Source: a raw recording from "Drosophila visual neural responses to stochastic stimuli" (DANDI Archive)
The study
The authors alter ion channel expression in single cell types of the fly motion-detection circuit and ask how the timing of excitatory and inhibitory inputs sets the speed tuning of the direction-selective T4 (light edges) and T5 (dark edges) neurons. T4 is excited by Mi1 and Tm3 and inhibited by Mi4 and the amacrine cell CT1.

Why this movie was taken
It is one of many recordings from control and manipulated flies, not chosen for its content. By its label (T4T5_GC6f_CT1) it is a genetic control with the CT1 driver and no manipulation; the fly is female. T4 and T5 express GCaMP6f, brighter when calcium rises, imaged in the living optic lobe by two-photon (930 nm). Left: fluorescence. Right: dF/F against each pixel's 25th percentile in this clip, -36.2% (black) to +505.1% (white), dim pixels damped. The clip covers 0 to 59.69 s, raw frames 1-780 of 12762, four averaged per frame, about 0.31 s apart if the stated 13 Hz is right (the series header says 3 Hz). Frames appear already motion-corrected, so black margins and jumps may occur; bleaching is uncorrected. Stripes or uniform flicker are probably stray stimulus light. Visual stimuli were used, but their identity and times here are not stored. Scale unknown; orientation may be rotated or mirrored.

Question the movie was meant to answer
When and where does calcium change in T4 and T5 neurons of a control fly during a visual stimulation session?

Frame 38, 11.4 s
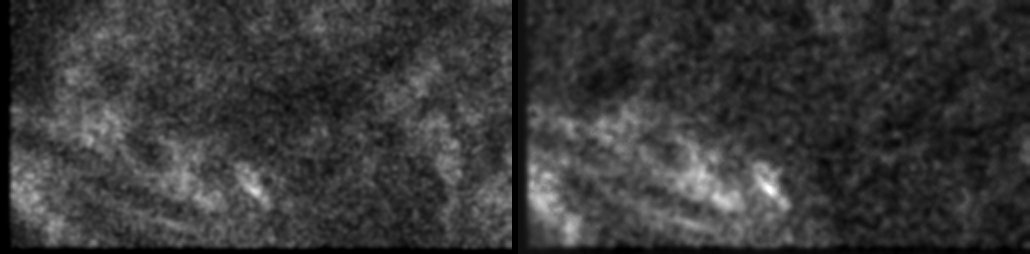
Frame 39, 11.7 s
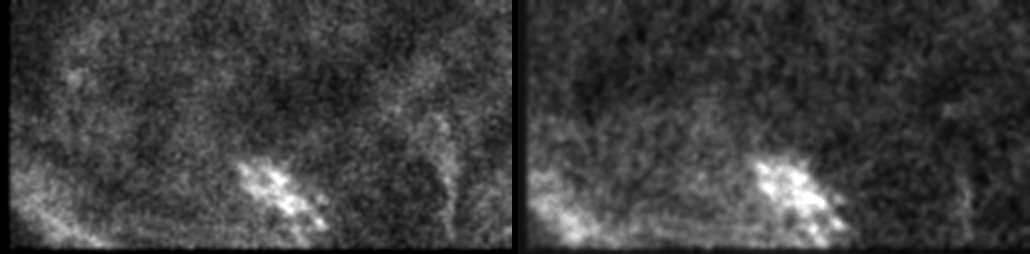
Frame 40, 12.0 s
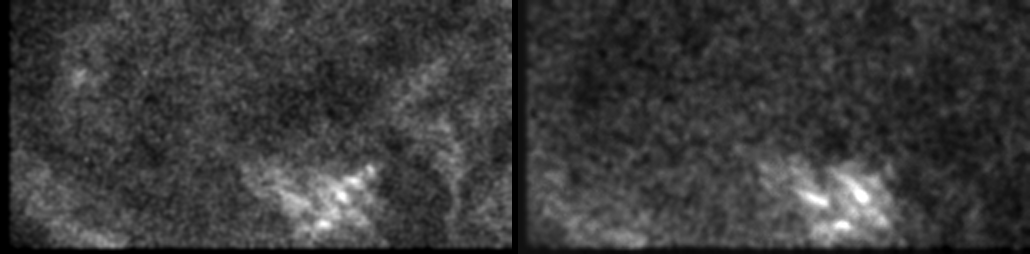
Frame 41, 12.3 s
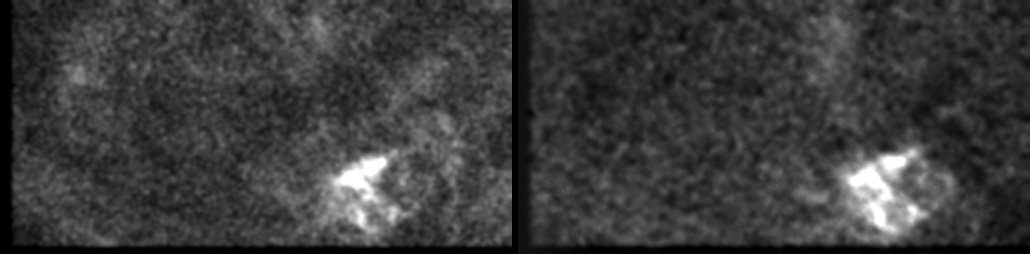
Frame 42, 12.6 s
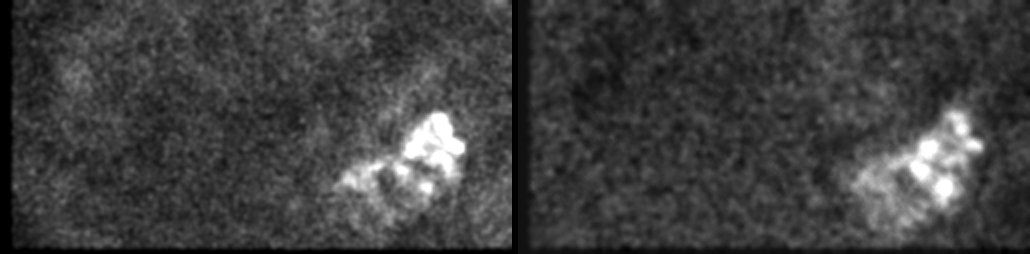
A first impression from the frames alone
Corner tissue is active in both brightening waves and quiet in both darkening waves: a possible T4 dendrite or T4 axon compartment. Seen in frames: the corner strip and its fibres light up at 11.1-12.0 s (wave 1) and 35.1-36 s (wave 3), although those waves cross the field in opposite orders. In the sampled frames of wave 2 (23.7-26.5 s) and late in wave 4 the strip stays near baseline, apart from a faint thin line near 48.9-49.2 s. The notes describe it only as a second responding layer. Established: T4 dendrites of all four direction subtypes intermingle in the proximal medulla, while T5 dendrites lie in the lobula. Inference: a light-edge-only, direction-independent region would fit medulla layer 10 or T4 axons, giving an anatomical landmark that the recording lacks. Only two cycles of each polarity are available.

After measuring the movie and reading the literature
Light-edge-only strip is probably T4 dendrites
In a fly's motion-vision centre, a strip at the edge of the view lights up in both waves when the screen brightens and stays near silent in both when it darkens, probably because it holds the input branches of the light-edge cells called T4.

What could not be tested comes first: there is no stain, no stimulus log, no vertical motion, and one wave per direction and polarity. Cell and layer names are therefore inferred.

T4 and T5 neurons share the lobula plate as output but their inputs lie apart: T4 dendrites in the innermost medulla layer, T5 dendrites in the lobula. A mixed recording should hold a place that sees only light edges and, because four T4 subtypes mix there, has little preferred direction. The first reader proposed that a corner strip is this place.

The pixels agree. With whole-field flicker regressed out, the strip brightens by 52 and 27 SD in 2 of 2 full light waves and stays within noise in 2 of 2 dark waves, while other tissue gives dark responses of 41 and 71 SD. Only 4 of 254 shifted outlines that respond in both light waves are comparably light-only. Activity runs along the strip in opposite directions in the two light waves, with shifts of at most 0.4 px.

The observation needs narrowing. The left band is also mainly light-driven in both waves, and the fibre zone reaches 5.5 and 6.9 SD in dark waves, with one thin fibre lit at 48.3-48.9 s. This fly's strip prefers the first wave (0.18 to 0.36).

Other flies: including this one, 5 of 5 testable flies have a strip lit in both light waves; in 4 of 5 the dark response is at most 0.17 of the light one, in the fifth 0.28, in a movie with many bad frames. In rec_15982465 thin fibres leave the strip, cross a gap and end in bright clumps.

Against: that same strip also rises at 30.2 and 53.2 s, before the field brightens fully, other flies rise at the start of brightening, and small dark responses of 3-4 SD cannot be excluded in two flies. In rec_15982465 light-only behaviour is common outside the strip too.

Could processing have made it? Four-frame averaging limits timing to 0.31 s, so the order along the strip rests on about 1.5 frames, and it can hide brief dark responses. dF/F scaling did not make it, since I measured the fluorescence panel. The clip is the first 780 of 12762 raw frames, so later cycles may differ. Outlines were drawn by hand.

T4 dendrites remain the best explanation, about 85%; indicator leak into ON-type medulla cells and T4-rich lobula plate are the main rivals. This is textbook organisation made visible (PMC7069908). The source paper could not be opened. What is left is a practical landmark for unlabelled recordings.

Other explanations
(1) Stray light or display scaling: under 2%. It would follow the field plateau; the strip gives brief, ordered transients after that plateau is regressed out.
(2) Movement of bright tissue: about 1% in the main movie (shifts at most 0.4 px); not excluded for rec_15982574.
(3) GCaMP in ON-type medulla cells through the driver lines (CT1, Mi1 or Mi4): about 6%. They would also be light-only there. Against: the strip appears with all three drivers, and fibres join it to deeper tissue in rec_15982465; Mi cells lack such fibres (general knowledge). A common leak is not excluded.
(4) T4-rich lobula plate where T5 responds weakly: about 6%. Fits the left band; rec_15982465 shows that such tissue exists. Against it for the strip: the fibre-crossed gap and small wave preference in 3 of 5 flies.
(5) T4 cell bodies: about 1%. T4 and T5 bodies share the lobula plate cortex, so dark edges should show.
(6) Thin fibre at 48.3-48.9 s: T5 neurite or T4 residual OFF response; undecided, one event.

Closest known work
Nearest: PMC7069908 (opened; review). Same: T4 responds to ON edges with little or no OFF response, T4 dendrites sit in medulla layer 10, subtypes separate by lobula plate layer (citing Maisak 2013). Differs: cells are identified by genetic line, not by an unlabelled strip in a mixed T4/T5 recording. Left as new: only the use of the strip as a landmark in these recordings.
PMC5582866 (opened): same anatomy and polarity, direction index per pixel in lobula plate layers; no passage I read uses the medulla strip as a landmark.
PMC6797552 (opened): T4 fibres in medulla bundles, T5 fibres in interleaved sheets; EM anatomy, no activity.
PMC8769539 (opened): contrast and direction indices separate T4 from T5 terminals in mixed GCaMP6f imaging; lobula plate only.
PMC13211874 (opened): T4/T5 axon terminals extracted from calcium imaging; C2/C3 are also ON-only and non-directional in medulla.
PMC5047565 (seen in search only): lobula plate maps of terminals.

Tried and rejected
Background from a dark central patch was contaminated by a response at 34.5 s; replaced by the field's 10th percentile.
The calm SD of a check was inflated in other flies by the extra rises, which could hide dark responses. With noise from frame differences the largest dark-wave values are 3.8 SD (rec_15982465), 3.3 (15982536) and 1.3 (15982860); quiet stretches of the same flies reach 3.2, 2.6 and 3.9 SD. A small dark response in the first two is therefore not excluded.
A thin line in rec_15982465 seemed lit in the dark-wave map of a check. Its contrast is 23 in the 21-27.5 s window against 24 in calm frames; it lights at 27.7 s (107), just after, unexplained.
Strip outlines in all movies were drawn by hand with activity images in view, so they favour responsive tissue. rec_15982848 left out for jumps.

